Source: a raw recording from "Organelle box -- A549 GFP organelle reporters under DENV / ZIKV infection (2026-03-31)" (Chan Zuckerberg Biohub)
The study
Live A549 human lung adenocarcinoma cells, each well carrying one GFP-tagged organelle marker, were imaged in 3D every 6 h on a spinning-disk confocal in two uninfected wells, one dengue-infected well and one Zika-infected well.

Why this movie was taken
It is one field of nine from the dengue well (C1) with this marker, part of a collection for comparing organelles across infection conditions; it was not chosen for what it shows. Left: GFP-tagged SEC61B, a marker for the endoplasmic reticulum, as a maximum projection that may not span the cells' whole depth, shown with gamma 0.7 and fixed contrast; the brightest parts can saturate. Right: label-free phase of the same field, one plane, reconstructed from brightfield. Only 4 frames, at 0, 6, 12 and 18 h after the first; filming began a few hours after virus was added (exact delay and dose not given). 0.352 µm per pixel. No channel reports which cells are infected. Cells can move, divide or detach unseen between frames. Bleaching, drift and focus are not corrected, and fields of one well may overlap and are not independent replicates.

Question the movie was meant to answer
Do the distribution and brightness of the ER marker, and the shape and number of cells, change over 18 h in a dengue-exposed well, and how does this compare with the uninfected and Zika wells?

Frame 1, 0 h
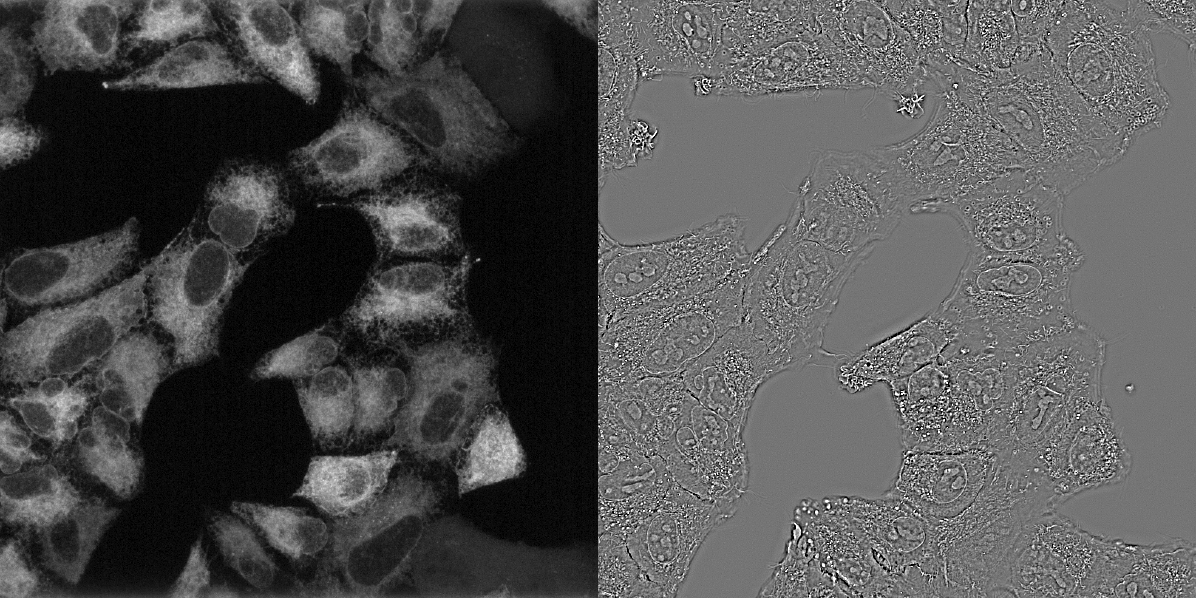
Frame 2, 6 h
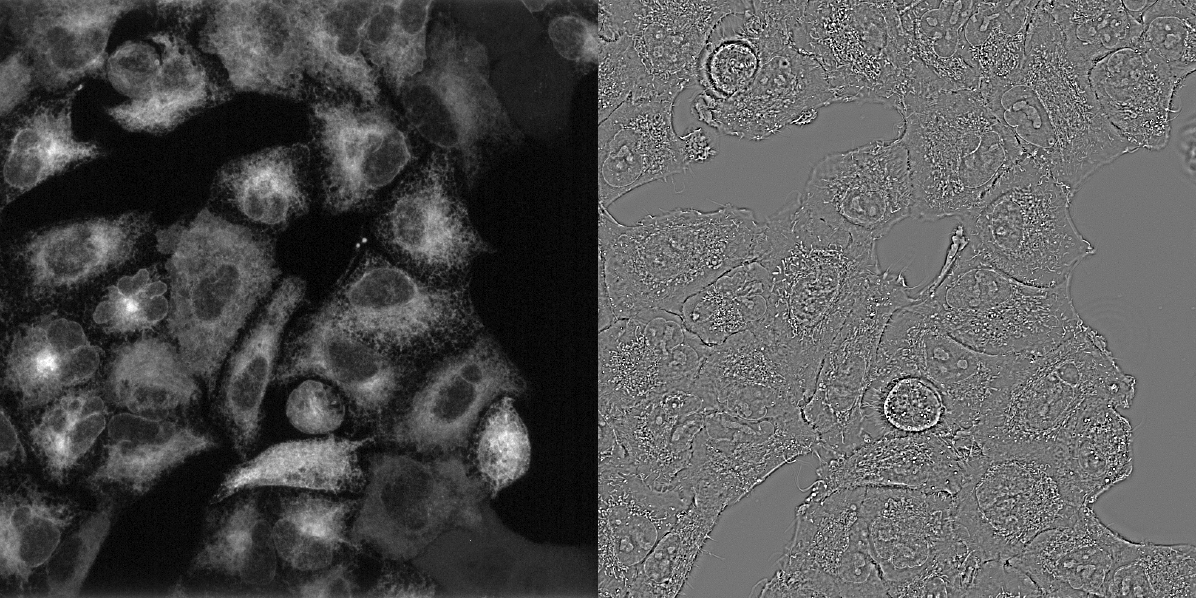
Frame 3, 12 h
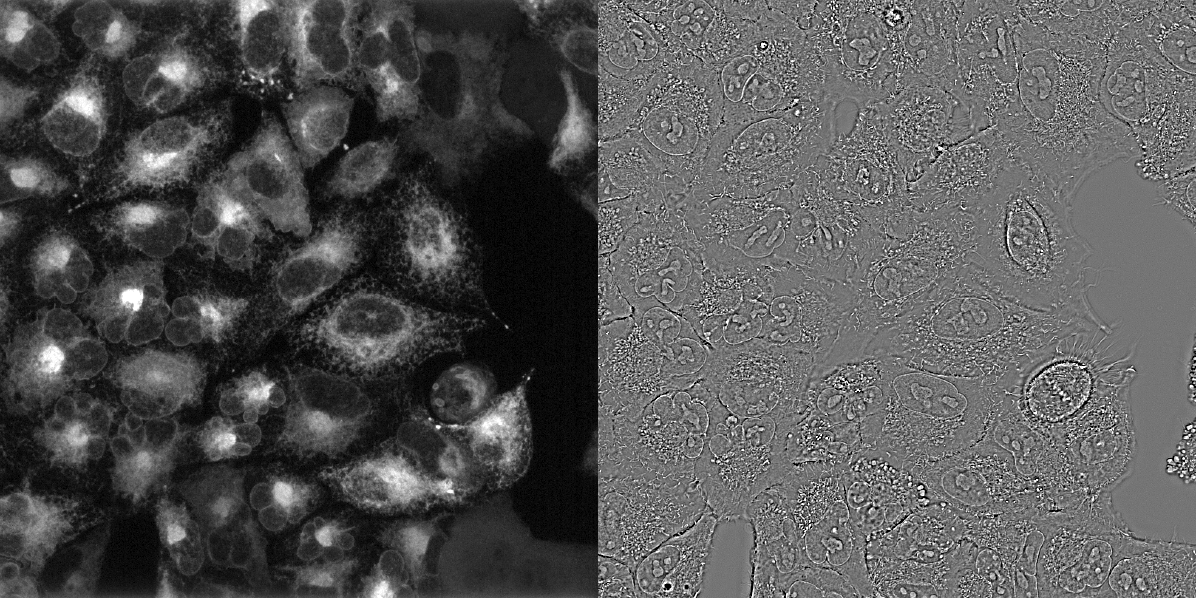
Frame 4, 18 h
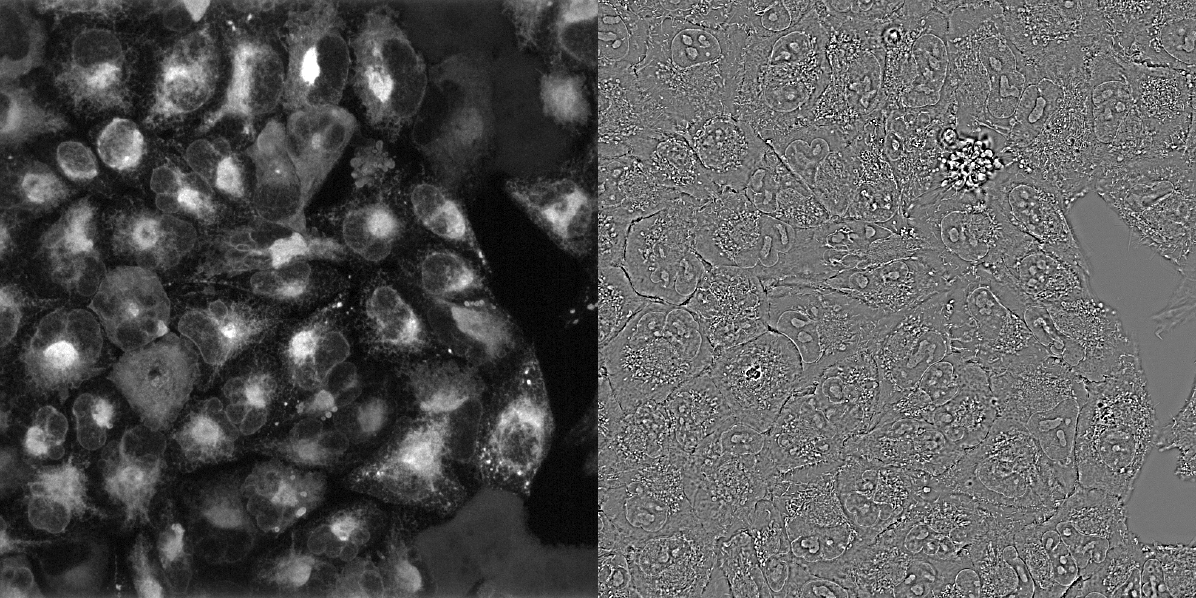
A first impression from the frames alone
Juxtanuclear ER masses appear mostly between 6 and 12 h, then stop multiplying and may become more compact. Scattered foci at 6 h become common by 12 h, and the patch count then levels off (12, 26, 25 in the earlier notes). At 18 h several masses look solid with sharp borders, such as the elongated saturated one near the top, whereas many at 12 h grade into the surrounding network. That suggests two steps: gathering of ER, then compaction or stacking into a denser compartment. In other work dengue and Zika concentrate ER next to the nucleus. The sharper borders could also come from saturation and fixed contrast, so the second step is an inference.

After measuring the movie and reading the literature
Dengue gathers ER by 12 h; no later compaction
In a dengue-exposed well the endoplasmic reticulum of many cells gathers into a bright clump beside the nucleus mostly between 6 and 12 h of filming, and over the next 6 h the clumps as a group do not tighten and more of them are large.

What could not be tested comes first: no viral marker, no tracking, no z-stacks and no FRAP, so cause and the fate of single masses stay open. The statements below concern populations of projected masses in three fields of one dengue well.

In that well the endoplasmic reticulum changes abruptly. At 0 h it is a spread network; at 6 h a few cells carry a bright knot beside the nucleus; by 12 h many do. Masses at least four times brighter than their surroundings number 1, 6, 26, 34 at the four times in this field, 0, 5, 18, 17 and 0, 5, 23, 20 in two more dengue fields, and at most 4 per frame in two uninfected fields, one per control well. One Zika field rises over the same interval. Crowding is a poor explanation, since one control field also reaches 90% cell cover with none.

"Then stops multiplying" is weaker than first reported. A size-capped count was flat (25, 25), but the outlines show the cap discards large masses at 18 h. Without it this field still gains masses, while the other two are level. The rise slows in 3 of 3 fields and stops in 2 of 3.

Compaction after 12 h is not supported. In unclipped masses, 6 to 12 h brings smaller area (0.69-fold), steeper edges (1.24-fold) and more contrast (1.57-fold). From 12 to 18 h slope changes 0.99-fold (95% CI 0.90-1.10), contrast 0.93-fold (0.80-1.10), area 1.20-fold (0.98-1.49). Masses above 80 µm² go from 2 of 67 to 18 of 71, so growth is the better description. Against this reading, slope rises slightly in 2 of 3 fields, without significance, and falls in one. The measure responds to blur: 2 px lowers it 17%. Clipped pixels do not increase, and solid clipped masses exist at 12 h too. The bootstrap treats masses as independent although the fields share a well.

Could the processing produce this? Fixed contrast and saturation can make a few masses look solid. Maximum projection can pile up signal where cells are thick, and flattening hides volume; the uninfected wells had the same processing without the masses, but virus-induced thickening could contribute.

The best explanation is one-step gathering of ER into a perinuclear compartment, inferred to be the one flaviviruses are known to build. Live imaging of Zika already shows such compartments converging and growing, with dengue stated to do likewise (PMC10754076), and dengue ER intensity rising over comparable hours (PMC9640912). The record reports no result. The confirmed part is known behaviour in another cell line; the part that would have been new does not survive measurement. A possible Zika-dengue difference in edge sharpness needs replicate wells.

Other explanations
(a) Gathering then compaction within each mass, about 10%. For: conspicuous solid masses at 18 h; slope rises slightly in 2 of 3 fields. Against: pooled slope ratio 0.99, area trend upward, large masses increase, clipped pixels do not. Asynchronous new masses or loss of the most advanced cells could hide it.
(b) Display saturation as the source of the impression of late solidity, about 70% for that impression only: the cited elongated mass is clipped, yet similar ones exist at 12 h. It does not create the masses; most are unclipped.
(c) Crowding or cell rounding, about 5%: un2_1 reaches 0.90 cell cover with no foci at 18 h.
(d) Maximum projection: a thicker juxtanuclear cell region piles up signal and could inflate brightness, area and edge. It applies equally to uninfected wells, which do not show the masses, but virus-induced cell thickening could contribute; not separable here (about 10% as a main cause).
(e) Focus or exposure drift, under 5%: DENV_3 fine-detail index 0.18-0.20 throughout; controls at the same fixed contrast unchanged.
(f) Well-level effect unrelated to virus, about 5%: the Zika well rises in the same interval, two uninfected wells do not. Stress within infected cells is not excluded.

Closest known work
Nearest: PMC10754076 (opened at passages). Live SIM of an ER reporter in Zika-infected HeLa cells: ER clusters grow, merge and converge into perinuclear main replication compartments; the share of cells with them rises from 16 hpi, over 80% at 32 hpi; individual area grows; dengue stated to do likewise. Same: perinuclear ER concentration over hours, and growth of area, not shrinkage. Differs: HeLa, mainly Zika, viral markers, fine time steps. 
PMC9640912 (opened at passages): live dengue reporter in U2OS; protease signal from about 8 hpi, half-maximum about 14 hpi, perinuclear ER intensity rising in step. Differs: intensity only, no mass shape.
PMC7708840 (opened at passages): Sec61β-GFP in Zika-infected U87, fixed 48 h; dense central tubular matrix with dsRNA. Differs: Zika, fixed, one time.
PMC3366941 (opened at passages): ER rearranged and enlarged 12 h after dengue; fixed, other cells and markers.
Left as new: only the A549/SEC61B setting and the measured lack of late tightening in dengue, neither a new kind of behaviour.

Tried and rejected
Size-capped counts (8-80 µm²) first suggested a plateau in the main movie; outlines showed the cap excluded large 18 h masses, so uncapped counts replace them. Share of field signal inside capped masses at 12 and 18 h (14.0 to 12.4, 9.7 to 6.0, 12.3 to 6.6%) has the same bias and is not used as evidence; it fell, so it gives no support to late concentration either. Loose ratio >2.5 masses also pick up ordinary perinuclear ER in controls (7-21 per field). Absolute thresholds are confounded by cell brightness. Per-nucleus counting failed as a plan because nuclei are lobed; tracking across 6 h gaps was not attempted. Folder other8 was present without my opening it; its numbering suggests ZIKV_3 but this is unconfirmed (view refused), so it is not counted among repeats.

